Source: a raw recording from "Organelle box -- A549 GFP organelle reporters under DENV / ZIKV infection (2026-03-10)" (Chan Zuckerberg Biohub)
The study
Live human lung adenocarcinoma A549 cells, each well carrying one GFP-tagged organelle marker, were imaged in 3D every 6 h on a spinning-disk confocal in two uninfected wells, a dengue-infected well and a Zika-infected well. For this marker the archive holds 16 dengue, 16 Zika and 31 uninfected fields.

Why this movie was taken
It is one field of the dengue well (C2), from a collection that lets organelle reporters be compared across infected and uninfected wells; it was not chosen for what it shows. Left panel: GFP-tagged H2BC21, a chromatin marker, as a maximum projection that may not span the whole cell depth (gamma 0.7, fixed contrast; the brightest parts can saturate). Right panel: label-free phase of the same field, one plane, reconstructed from brightfield. There are only 4 frames, at 0, 6, 12 and 18 h after the first; filming began a few hours after virus was added, dose not given. Scale 0.353 µm per pixel. No channel shows which cells are infected. Cells can move, divide or detach unseen between frames, and bleaching, drift and focus are uncorrected.

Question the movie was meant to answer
In a dengue-exposed well, what happens to the nuclei, the chromatin signal and the cells' number, shape and position over 18 h, if anything?

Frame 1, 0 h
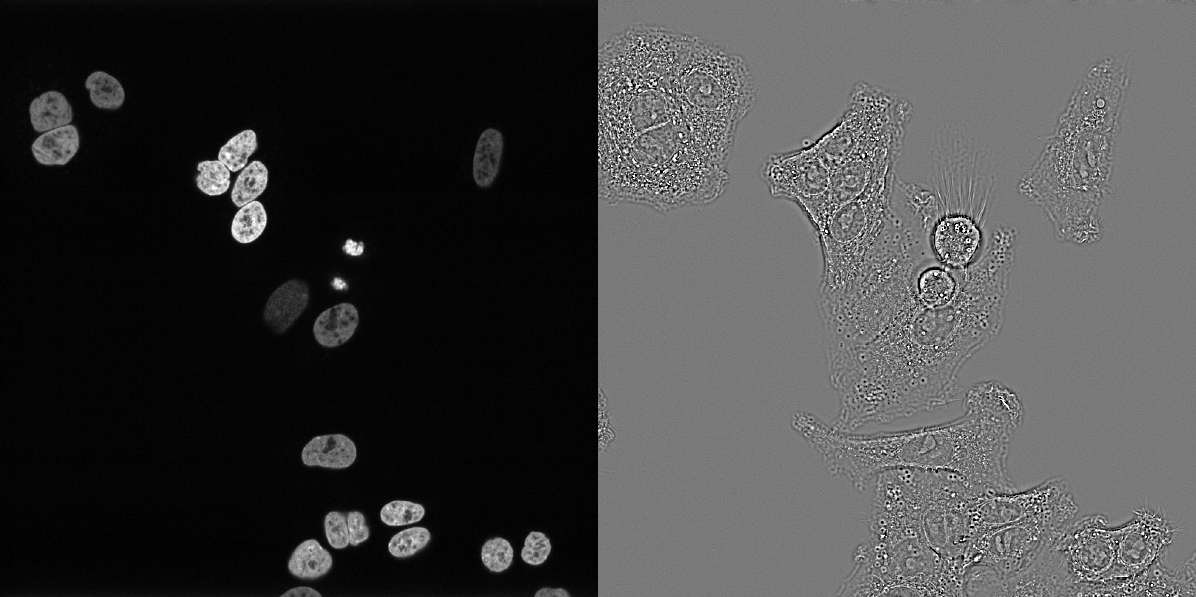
These are A549 lung epithelial cells, growing as small islands and a few single cells with bare substrate between them. GFP-tagged H2BC21, a core histone that packs with DNA into nucleosomes, reports chromatin amount and compaction, while phase shows the cell bodies. Dengue is known to replicate its RNA on ER-derived membranes in the cytoplasm, although its capsid and NS5 proteins can enter nuclei. Any chromatin change would therefore probably be indirect, through cell-cycle disturbance, stress or death, or through capsid binding histones, as reported elsewhere.

A few hours after virus addition, most cells look healthy. About twenty interphase nuclei are smooth and oval, with textured chromatin and dark nucleoli that exclude the histone, and the cells around them are flat and spread. Nuclear brightness differs widely but tends to match between neighbours, probably because related cells share a reporter expression level.

Two touching cells have rounded up, each with a small, intensely bright chromatin clump, and fine retraction fibres still tether the larger one. They are probably daughters finishing mitosis, but their unequal size and lumpy chromatin leave apoptosis possible. Nothing here identifies infected cells, so this frame is the baseline for later nuclear change, division or loss.

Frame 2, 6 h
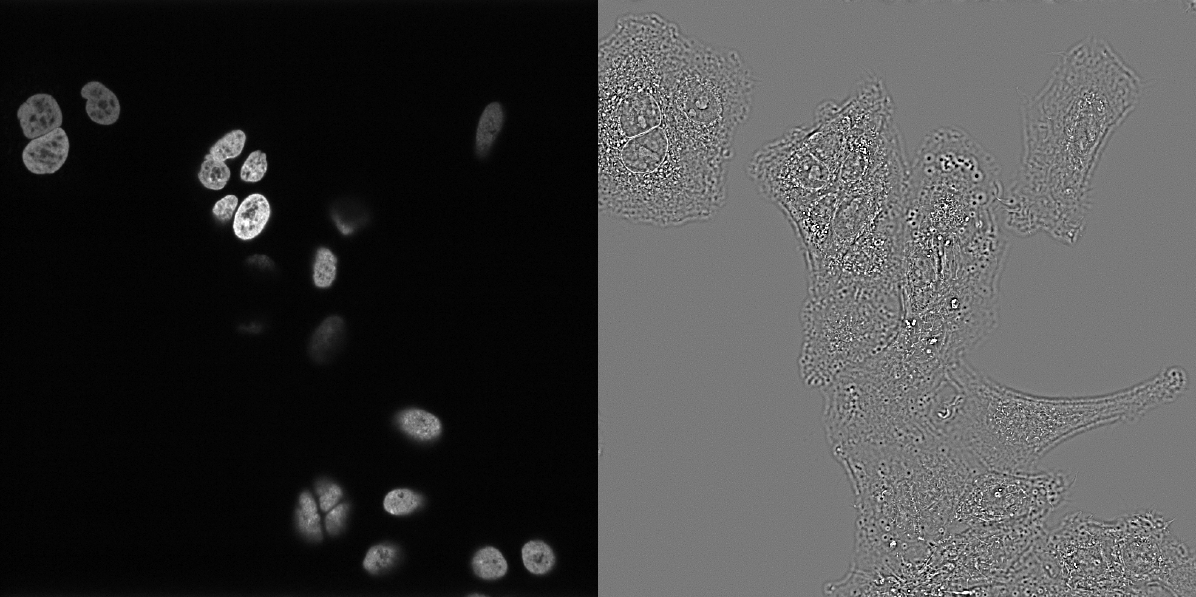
The two rounded cells have flattened back into the sheet, and no condensed or fragmented chromatin remains. This favours the earlier reading of mitotic exit over apoptosis: the spread cells now in their place hold a smooth oval nucleus and a blurred one, probably the decondensed daughters, though identities are uncertain across 6 h.

A second division probably happened beside them. The weakly labelled nucleus of the central island has gone, and two nuclei at least as faint now lie about 23 µm apart on its outer side, as expected if both inherited a low H2BC21 level. The bright cluster above has gone from four nuclei to five, two of them small, which suggests another division, although a neighbour could have moved in. Cells also migrate: one near the lower island sends out a long process over bare substrate, its nucleus apparently carried some 30 µm the same way, and three lower nuclei now press together.

Several central nuclei are blurred or lack nucleolar detail, probably because they lie partly outside the captured depth, so this is not evidence of chromatin loss. Visible nuclear number is roughly unchanged, with no obvious death or dengue-specific nuclear change. Infection may be early, or these cells uninfected.

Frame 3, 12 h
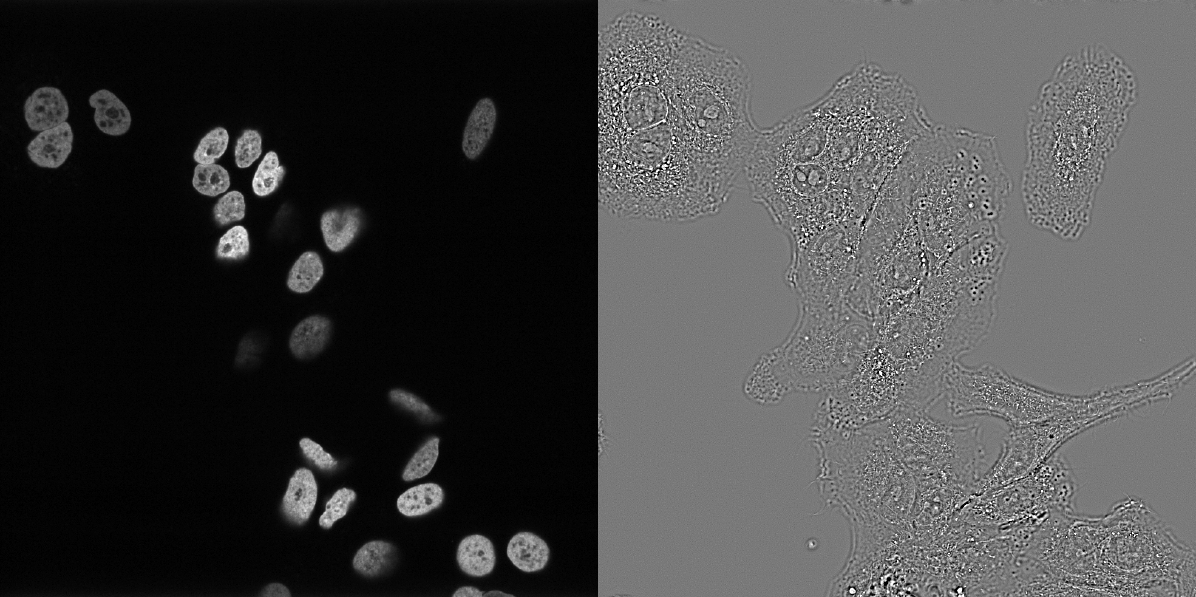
The cells are still cycling and migrating 12 h in, with no visible sign of virus-induced death. In the upper cluster the large, very bright nucleus is gone, and two smaller nuclei of similar high brightness now lie apart, taking the group from five to six. Its division between frames is the simplest explanation, each daughter inheriting the mother's strong H2BC21 label.

Lower down, the three crowded nuclei have separated and two have become narrow. An extra nucleus sits nearby, from division or migration. The cell with the long process has stretched further across bare substrate, and a slender cell now lies beneath it. The thin nuclei there probably reflect cytoskeletal tension and confinement, or a tilted view.

Several faint central nuclei now show texture and nucleoli, supporting partial depth capture rather than chromatin loss. Nuclear count rises modestly, with no condensed or fragmented chromatin. Dengue may be replicating in the cytoplasm without disturbing chromatin, or these cells may be uninfected.

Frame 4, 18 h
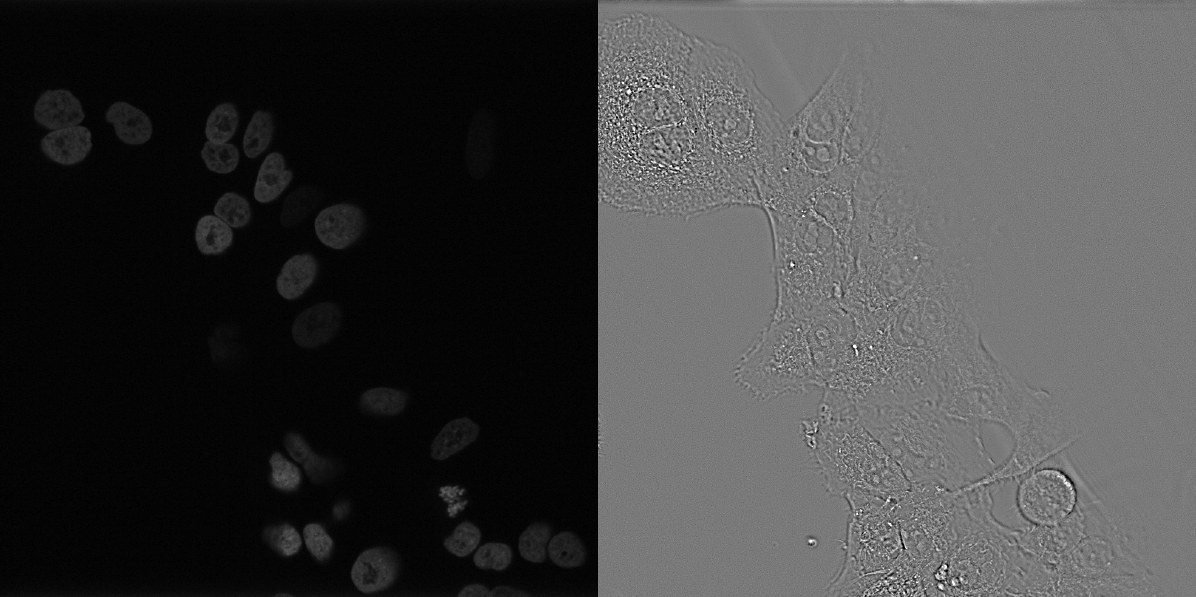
The cells keep dividing at 18 h. In the lower island one has rounded up, and its H2BC21-labelled chromatin has condensed into a loose cluster of small, separate pieces. These are probably prometaphase chromosomes in the cell whose bright nucleus lay there at 12 h. The smooth, unblebbed cell makes apoptosis less likely, but one frame cannot exclude it or a mitotic delay.

Nearby, two large nuclei of about 175 µm² have given way to four of about 115 to 140 µm², as if both cells divided, though neighbours could have moved in. Across the same island, the former trio has become about five nuclei plus a small dim body, which may be a partly captured nucleus or a micronucleus. The upper cluster stays at six. The two faint central nuclei persist, still far apart, fitting daughters of one weakly labelled cell. A thin, straight process still runs from the lower island toward the open substrate, but its outer part cannot be followed, so whether it retracted is unknown; the nucleus above it is probably the rounder one now, fitting relaxed tension or a changed view.

Nuclear signal falls unevenly, about threefold in parts of the upper-left trio but roughly twentyfold in the isolated cell, whose body also vanishes from phase. Loss in both kinds of image on the same side points to obstructed light or local defocus rather than histone loss or cell detachment. Growth continues without clear dengue-specific nuclear damage, but infection remains unknown.

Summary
In these A549 cells, H2BC21 packs with DNA into nucleosomes, so its GFP tag reports chromatin through the cell cycle. Over 18 h the cells mostly grow, divide and migrate. At 0 h two touching rounded cells hold compact chromatin. By 6 h they have flattened and smooth interphase nuclei lie nearby, which favours mitotic exit over apoptosis. Beside them, a weakly labelled nucleus is replaced by two equally faint ones that stay apart to 18 h, probably a second division. The upper cluster goes from four nuclei to five at 6 h and six at 12 h. That includes the probable division of its brightest nucleus, then no further gain. Lower down, crowded nuclei separate by 12 h, and a cell extends a long process whose outer part cannot be followed at 18 h. By then two enlarged nuclei have probably become four, and a rounded neighbour looks prometaphase. The islands join as cells spread into the gaps between them. The 18 h dimming ranges from about threefold in the upper-left trio to about twentyfold in the isolated cell, whose phase body also disappears, so obstructed light or local defocus is likelier than histone loss.

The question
The movie answers partly. Visible nuclei rise from roughly 22 at 0 h to about 30 at 18 h, although edge crossing and limited depth make counts approximate. Interphase nuclei keep their texture and nucleoli wherever they are well captured; elongation and crowding come and go, at 6 and 12 h. Condensed chromatin appears only in rounded cells at 0 and 18 h, best explained by mitosis, and no death is evident. Brightness at 18 h cannot be read as chromatin amount: a second field of this well loses signal and phase in the same way, while a third field and two uninfected fields do not. Those two uninfected fields also gain nuclei and show mitoses, so the division here is nothing unusual. In the third dengue-well field one cell shrivels and blebs by 18 h, but a single death does not show a viral cause. Whether dengue changed anything is not answered: infection is unmarked and 6 h gaps hide events. Absence of damage could mean no infection, early infection or tolerance.

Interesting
1. The paired lower-right nuclei enlarge from about 110 to 125 µm² at 0 h to about 175 µm² at 12 h, then both seem to divide by 18 h. They may be sister cells with matched cycles, progressing despite virus exposure. Moderately sure. Lineage tracking every 10 min with a FUCCI cell-cycle reporter and viral staining would test this.

2. The upper-left trio stays at three while other groups gain nuclei, and two of its nuclei remain pressed together throughout. They could share a binucleate cell after failed cytokinesis, or be two slow-cycling neighbours; phase does not settle it. Low confidence in binucleation. A membrane stain, DNA-content measurement and EdU labelling would distinguish these, with uninfected wells for comparison.

3. Large round vesicles line the outer margins of central cells at 6 and 12 h, near the probable post-mitotic daughters. They could be macropinosomes from active spreading or lipid droplets, which dengue multiplied in infected BHK cells by 48 h [PMC2760139]. Fairly sure they are present, unsure of their identity. Fluorescent dextran uptake, a lipid dye and dengue NS3 or dsRNA staining would test this.

